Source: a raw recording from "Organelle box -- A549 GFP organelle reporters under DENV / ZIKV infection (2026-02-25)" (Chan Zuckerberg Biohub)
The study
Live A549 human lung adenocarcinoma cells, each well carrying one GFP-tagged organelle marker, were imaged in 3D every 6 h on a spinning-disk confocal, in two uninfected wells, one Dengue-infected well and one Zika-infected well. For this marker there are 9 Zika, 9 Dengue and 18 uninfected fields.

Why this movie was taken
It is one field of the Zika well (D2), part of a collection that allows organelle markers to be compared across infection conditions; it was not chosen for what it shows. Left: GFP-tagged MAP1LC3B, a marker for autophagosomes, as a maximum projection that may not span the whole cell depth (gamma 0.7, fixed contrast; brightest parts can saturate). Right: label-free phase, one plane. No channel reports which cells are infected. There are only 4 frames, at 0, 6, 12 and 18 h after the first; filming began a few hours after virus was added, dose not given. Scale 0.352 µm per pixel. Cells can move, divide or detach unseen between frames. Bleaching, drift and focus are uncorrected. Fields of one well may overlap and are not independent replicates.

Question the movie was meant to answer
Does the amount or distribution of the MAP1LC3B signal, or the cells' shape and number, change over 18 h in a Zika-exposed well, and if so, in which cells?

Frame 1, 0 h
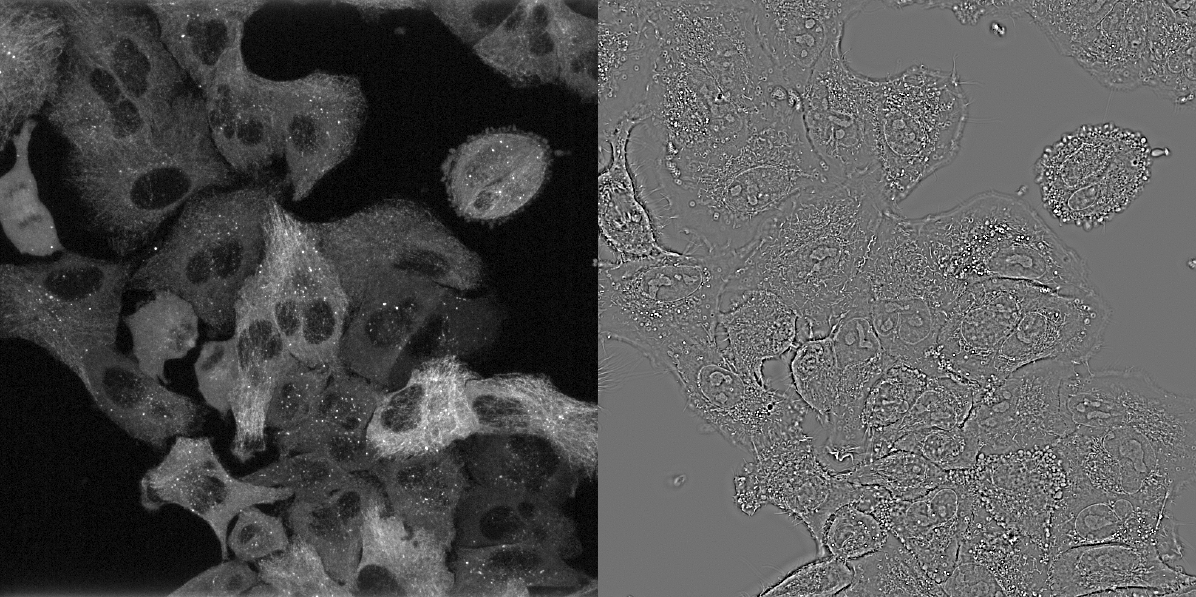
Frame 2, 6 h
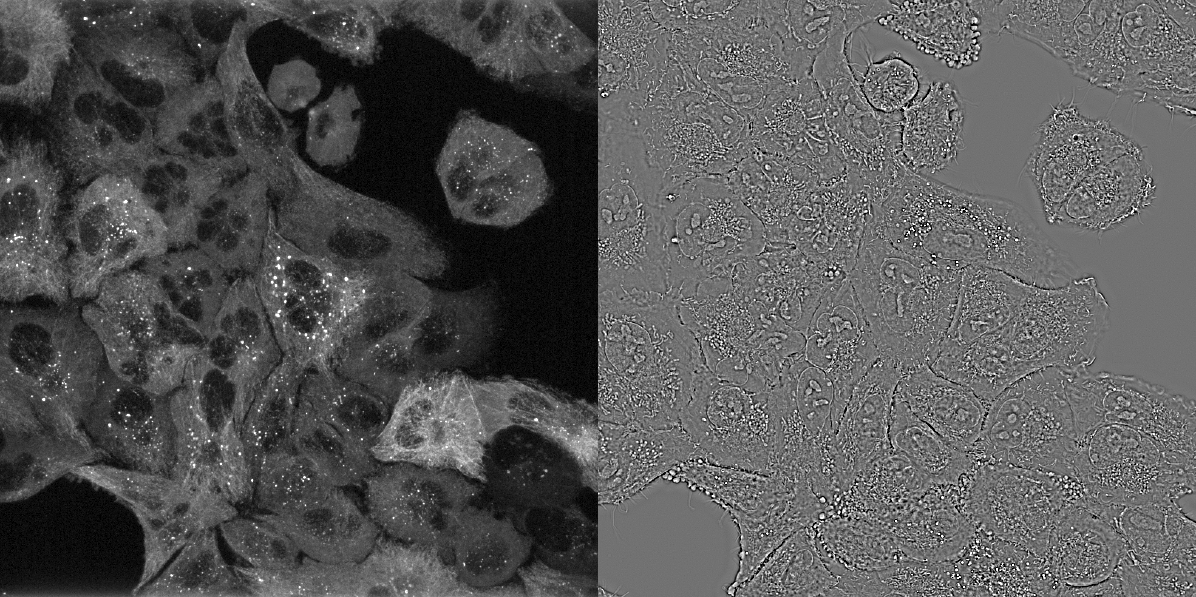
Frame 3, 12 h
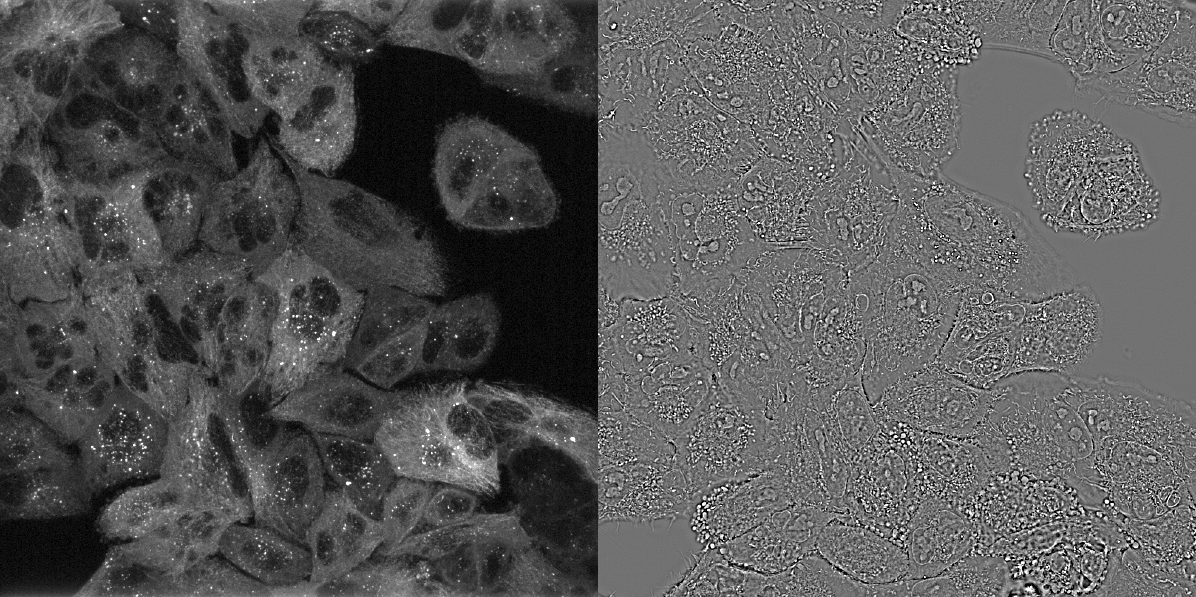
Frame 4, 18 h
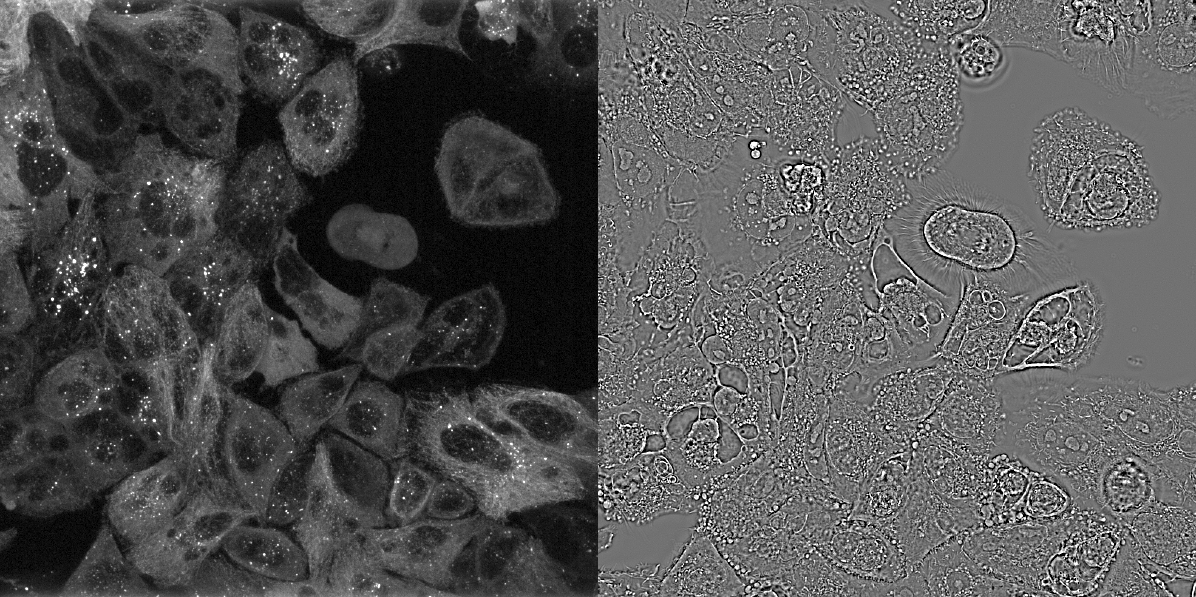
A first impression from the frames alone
Large vacuoles without an LC3B coat appear within one 6 h interval, possibly preceded at the edge by small clear bodies. Seen: at 18 h, sharply bounded clear spaces fill much of several cells, including a compact edge cell and a lower-left cell, where 12 h showed ordinary granular cytoplasm. Their borders carry no continuous LC3B rim. At 12 h, cells at the same edge already held small round clear bodies. Established: Zika has been reported to swell the ER into vacuoles in other cells, whereas autophagosomes, LC3-associated phagosomes and stressed endolysosomes that recruit LC3 would carry LC3B on their membrane. Inference: a compartment that does not recruit LC3B (ER, macropinosome or ordinary endosome) may swell and fuse within hours, with the small bodies as precursors. Vacuoles were noted in the other two Zika fields and not in three uninfected fields, but these are not independent wells.

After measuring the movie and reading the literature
Zika-well cells fill with large clear vacuoles
By 18 hours of filming, at least five cells in one field of the single Zika-exposed well contained big clear bubbles, and the eight bubbles whose walls could be measured against cell material showed no strong coat of the autophagy marker LC3B; this resembles Zika damage already described in other cells, though no marker here shows the cause.

First, what could not be tested. No marker shows which cells are infected or which compartment swells, there is one Zika well, and scoring was by eye and unblinded. Cause and mechanism are therefore inference.

What is seen: by 18 h at least five cells of the main field (right edge, mid-sheet, three lower-left) contain large clear spaces with sharp borders, where 12 h showed mostly granular cytoplasm. Nine outlined vacuoles, seven here and two in ZIKV_2, span 23-117 µm², and nine of nine coincide with GFP holes, so these are inside cells. Some slit-like spaces may be gaps. Timing is looser than claimed: a ZIKV_2 cell already had a crescent vacuole at 12 h.

In eight of nine outlines the rim GFP was 0.68-1.06 times the cytoplasm outside; the ninth gave 1.60 beside cell-free background. One LC3-bright ring gave 3.87. A strong coat is thus unlikely. Cruder outlines gave some ratios of about 1.15-1.45, and the headline edge cell was inspected but not measured, so a weak coat remains possible.

Small round bodies at 12 h belong to two neighbours of the edge cell, not to it. They grow in number and size by 18 h, but no conversion to a large vacuole was seen. Incomplete septa in a ZIKV_2 rosette are compatible with merging.

Could processing produce this? The GFP maximum projection can blur a thin rim and fill holes with signal from above or below, so it could hide a weak coat; it would not create dark holes aligned with phase outlines. The phase panel is one filtered plane: a vacuole above or below it is missed, which could make onset look sudden, and its contrast rose over time (SD 30 to 42).

Vacuolated cells appear in two of two other Zika fields (same well), and none comparable in two of two uninfected fields. The single Dengue field has small round bodies of uncertain nature, so specificity over Dengue is unproven. Automatic counts were unreliable.

Best explanation: Zika cytopathic vacuolization, probably ER swelling (65%). The nearest opened papers describe it in myoblasts, neural progenitors and a review. Swollen macropinosomes also lack LC3, so this marker cannot choose. Monel 2017 could not be opened. The record reports no vacuoles. What remains new is modest: a live A549 example with an LC3B readout.

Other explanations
1) Swollen macropinosomes or endosomes (methuosis-like), about 22%. For: drug-induced macropinocytic vacuoles also lack GFP-LC3. Against: only the position around a nuclear/granular island, which is weak. Dextran test not possible.

2) Density, ageing, imaging stress or a well effect unrelated to virus, about 10%. For: one Zika well, crowded main field, Dengue field with small bodies. Against: not seen in crowded uninfected1_8. Density was not matched or counted.

3) LC3-coated autophagic or LC3-associated compartments, about 3%. Against: 8 of 8 interpretable rims at 0.68-1.06 versus one control ring at 3.87. A weak coat could be missed, and some a check ratios exceeded 1.

4) Gaps between retracting cells: unlikely for the outlined examples (GFP-lit cytoplasm around them, closed outlines), possible for slit-like spaces such as x~180, y~385.

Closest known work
Nearest opened: PMC7508361: Zika-infected human myoblasts, caspase-independent paraptosis-like vacuolization, strong at 48 h by EM; its introduction says the cytopathic effect in most cell lines is marked by massive vacuolization. Same: large vacuoles after Zika. Differs: cell type, EM of fixed cells. What is left as new: a live A549 example with an LC3B readout, in one well.

PMC6971992 (opened; review): cites Monel et al. 2017 for time-lapse and EM evidence of extensive ER-derived vacuoles and paraptosis-like death. Differs: review; A549 and an LC3 rim not in the passages read.

Monel 2017 EMBO J, PMC5470047: opening attempted, not in the open collection. Known only through citing papers (HeLa, fibroblasts, astrocytes per PMC9555206). Whether it tested LC3 is unknown to me.

PMC9555206 (opened): 217 of 247 infected neural progenitors (88%) contain vacuoles. Differs: cell type; no LC3 in the passages read.

PMC9267113 (opened): Jaspine B causes macropinocytic vacuoles in A549; in MCF7 they do not colocalise with GFP-LC3. Same: LC3-free vacuoles. Differs: drug.

PMC13288479 (opened): Zika and West Nile aggresomes in A549; no match for vacuol, LC3 or paraptosis.

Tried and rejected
Automatic vacuole detection from closed phase outlines: strict versions missed vacuoles plainly visible, so their zeros count for nothing. The loose version gave 11, 7 and 7 hits in the Zika fields at 18 h and 0 in the Dengue and both uninfected fields, but also 2 and 2 in uninfected2_5 at 6 and 12 h and 5 in ZIKV_6 at 12 h. Other settings gave 1-2 in uninfected2_5 at 18 h. Many hits were rounded or mitotic cells and debris; not used as frequency. Watershed outlines cut through several vacuoles and gave some rim ratios above 1; replaced by hand polygons, which I placed knowing the hypothesis. First control-ring measurement returned NaN and was redone.

